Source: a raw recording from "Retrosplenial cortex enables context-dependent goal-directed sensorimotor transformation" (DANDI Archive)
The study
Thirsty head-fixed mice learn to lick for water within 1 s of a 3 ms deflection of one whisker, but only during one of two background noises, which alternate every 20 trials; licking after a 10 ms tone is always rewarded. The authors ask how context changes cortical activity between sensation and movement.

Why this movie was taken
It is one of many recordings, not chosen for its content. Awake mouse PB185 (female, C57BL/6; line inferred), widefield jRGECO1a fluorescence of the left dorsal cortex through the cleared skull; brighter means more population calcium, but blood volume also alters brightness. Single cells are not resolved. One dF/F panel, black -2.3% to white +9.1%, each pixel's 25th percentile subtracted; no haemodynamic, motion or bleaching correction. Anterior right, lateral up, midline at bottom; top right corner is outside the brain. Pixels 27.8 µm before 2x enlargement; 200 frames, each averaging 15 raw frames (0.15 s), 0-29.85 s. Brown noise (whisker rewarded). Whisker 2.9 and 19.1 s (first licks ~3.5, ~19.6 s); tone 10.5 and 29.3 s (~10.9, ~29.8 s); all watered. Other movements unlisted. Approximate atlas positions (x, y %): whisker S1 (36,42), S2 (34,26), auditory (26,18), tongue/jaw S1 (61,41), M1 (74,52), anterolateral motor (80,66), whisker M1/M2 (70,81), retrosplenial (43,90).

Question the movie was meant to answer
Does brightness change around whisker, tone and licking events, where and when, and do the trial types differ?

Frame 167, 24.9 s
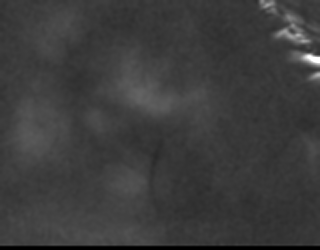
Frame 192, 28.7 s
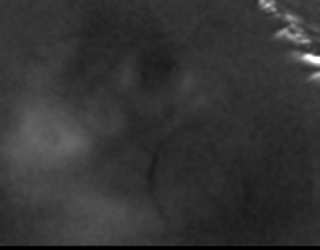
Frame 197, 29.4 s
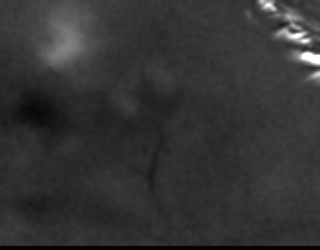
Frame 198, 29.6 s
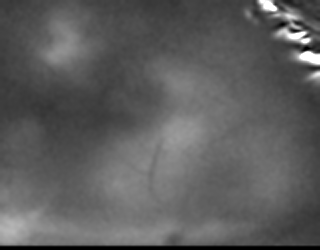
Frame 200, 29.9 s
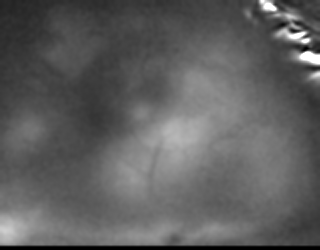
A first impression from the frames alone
Large cortical territories go dark and recover within one or two 0.15 s steps, with sharp borders. Seen: posterior areas drop in one step at 27.45 s. A sharply bounded territory reaches the display floor by 27.75 s and mostly clears in the next step. Visual cortex falls from raised to floor again at about 28.9 s, while the brain's edge stays steady. A similar block over whisker to tongue/jaw S1 appears at about 6.45-6.8 s. Known: blood signals usually change over about a second, and jRGECO1a itself decays over hundreds of milliseconds, so such falls demand near-complete loss of ongoing activity from a high tonic level, or some other cause. Inference: area-sized pauses in firing (local off-periods) in a mouse working at a task. The borders may follow area or thalamocortical territories. This differs from the task responses because it occurs between trials and is negative-going.

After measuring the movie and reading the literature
Brief area-sized cortical dimming between trials
Between trials, patches of the mouse's cortex up to a few square millimetres in size dim for about 0.15 to 0.6 seconds and then brighten again; similar dimming appears in all five calcium recordings examined and not at that size in the single calcium-blind control, so it is probably the low phase of ordinary fast resting brain activity, although nobody recorded the neurons' firing.

What cannot be tested comes first: no spikes, hippocampal signal, pupil or sleep measure, and no raw 100 Hz traces. Whether firing stops is therefore unknown.

The dimming itself is real. Retrosplenial cortex darkens at 27.3 s; one 0.15 s step later visual and medial parietal cortex have fallen by about 2.7%. By 27.75 s about 4 mm2 is dark, and most is back in the next step. A fall at 28.9 s is confined to posterior lateral cortex, probably visual, but lasts about 0.45 s, longer than described. The S1 block at 6.45-6.75 s took about 0.6 s to develop. The "sharp borders" are largely the display floor: outside it brightness ramps over 0.5-1 mm, and bright spots have comparable or steeper edges.

The brain's edge is quiet during the late events and no frames repeat. Averaging 15 raw frames blurs change in time and cannot invent a fall; the percentile subtraction and clipping only create the black-block look. At a fixed 1.5% threshold, local dark events larger than 0.3 mm2 number 11, 29, 19, 15 and 36 in five of five calcium movies (three mice) and none in the single tdTomato movie; visual troughs number 62 against none. Two measurements go the other way. With thresholds scaled to each movie's own variability, tdTomato has 3 events and the calcium movies 1 to 7, so the contrast is in amplitude, not relative shape. In retrosplenial cortex the fast variance is only about 3.6 times tdTomato's, against 9-15 times in visual and S1 regions. Blood and movement are thus less well excluded near the midline.

The interpretation as pauses in firing is partly supported. A local drop in population activity is likely; silence is not shown. Rises are as common as drops, and the Thy1 indicator's half-decay of 110-180 ms allows such falls with partial reduction (mouse line assumed). I also tested an attractive pattern from the two clearest posterior events, retrosplenial cortex leading. It fails as a rule: lead 11, tie 20, lag 11, absent 20 of 62. This weakens a ripple-related account.

The source paper shows trial averages and pre-stimulus correlations, with no single-trial dark patches in the passages read. The nearest known work images the same indicator in quietly resting mice and finds strong local fluctuations, including in visual and lateral somatosensory cortex; awake voltage imaging finds local waves and a 2 Hz maximum. What remains is a description of area-sized troughs between trials of a task: a modest case of a known phenomenon.

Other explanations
1. True local OFF periods / local sleep (near-complete cessation of firing), a subset of the best explanation: about 0.2. For: abrupt, area-sized, movement-free. Against: rises as common as drops, speed compatible with partial reduction, no sleep, pupil or spike measure.

2. Deactivation around hippocampal ripples: about 0.07. For: published effect strongest and fastest in retrosplenial cortex, and retrosplenial fell first in the two clearest posterior events. Against: the wider count fails. Of 62 visual troughs retrosplenial leads in 11, ties in 20, lags in 11 and is absent in 20. No hippocampal recording.

3. Haemodynamic darkening: about 0.08 for the fast blocks. For: no correction was applied; vessels change slowly in the same clip; the retrosplenial variance ratio to tdTomato is modest and the SD-scaled test does not separate tdTomato. Against: one-step area-shaped falls without matching vessel change; none at fixed threshold in tdTomato.

4. Movement, illumination or splicing: about 0.02. Edge steady, neighbours unchanged or brighter, no duplicated frames.

5. Display clipping: explains the hard-edged block look, not the drop.

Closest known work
PMC10592480 (opened at passages), the nearest: awake head-fixed Thy1-jRGECO1a widefield with haemodynamic correction; strongly varying activity in frontal, lateral somatosensory and visual cortex during quiet rest with minimal motion; visual 1-4 Hz power higher at rest. Same: indicator, imaging, areas, rest. Differs: no task; the passages read do not single out dark troughs. What is left as new is only the description of area-sized troughs between trials of a rewarded task.

PMC10015011 (opened at passages): awake voltage imaging, spectral maximum near 2 Hz, more local waves in wakefulness. Differs: voltage, no task.

PMC9876570 (opened at passages): awake deactivation around ripples, strongest and fastest in retrosplenial cortex. Differs: ripple-averaged, voltage.

PMC12632314 (opened at passages): induces OFF periods in awake mice and cites spontaneous 'local sleep' after extended wakefulness. Differs: induced, electrophysiology.

PMC4686423 (not opened, abstract): local slow waves from thalamic reticular activation.

PMC6181368 (opened at passages): Thy1-jRGECO1a half-decay 110-180 ms.

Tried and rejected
- Retrosplenial lead as a rule: rejected. Lead 11, tie 20, lag 11, no retrosplenial trough 20, of 62 visual troughs; step cross-correlation peaks at zero lag in all movies.
- SD-scaled threshold: does not separate jRGECO1a from tdTomato; only the fixed-amplitude comparison does.
- Duplicated or spliced frames: none.
- Edge movement: quiet.
- Unusual border sharpness: not found.
- Negative skew as evidence for pauses: not found in the visual ROI (-0.06), positive in many others; clipping censors it.
- Laser silencing in rec_16214017 as a zero-firing yardstick: unusable, one non-control trial with a light spot and large ongoing swings.
- tdTomato dark areas: mostly along the anterior edge with vessel changes.
- Projection/averaging/excerpting: no projection. Averaging 15 raw frames smooths and slows changes, so it cannot create a fall but hides true speed. The excerpt is one continuous 30 s run. Subtracting each pixel's 25th percentile and clipping make the floor and the 'block' look.

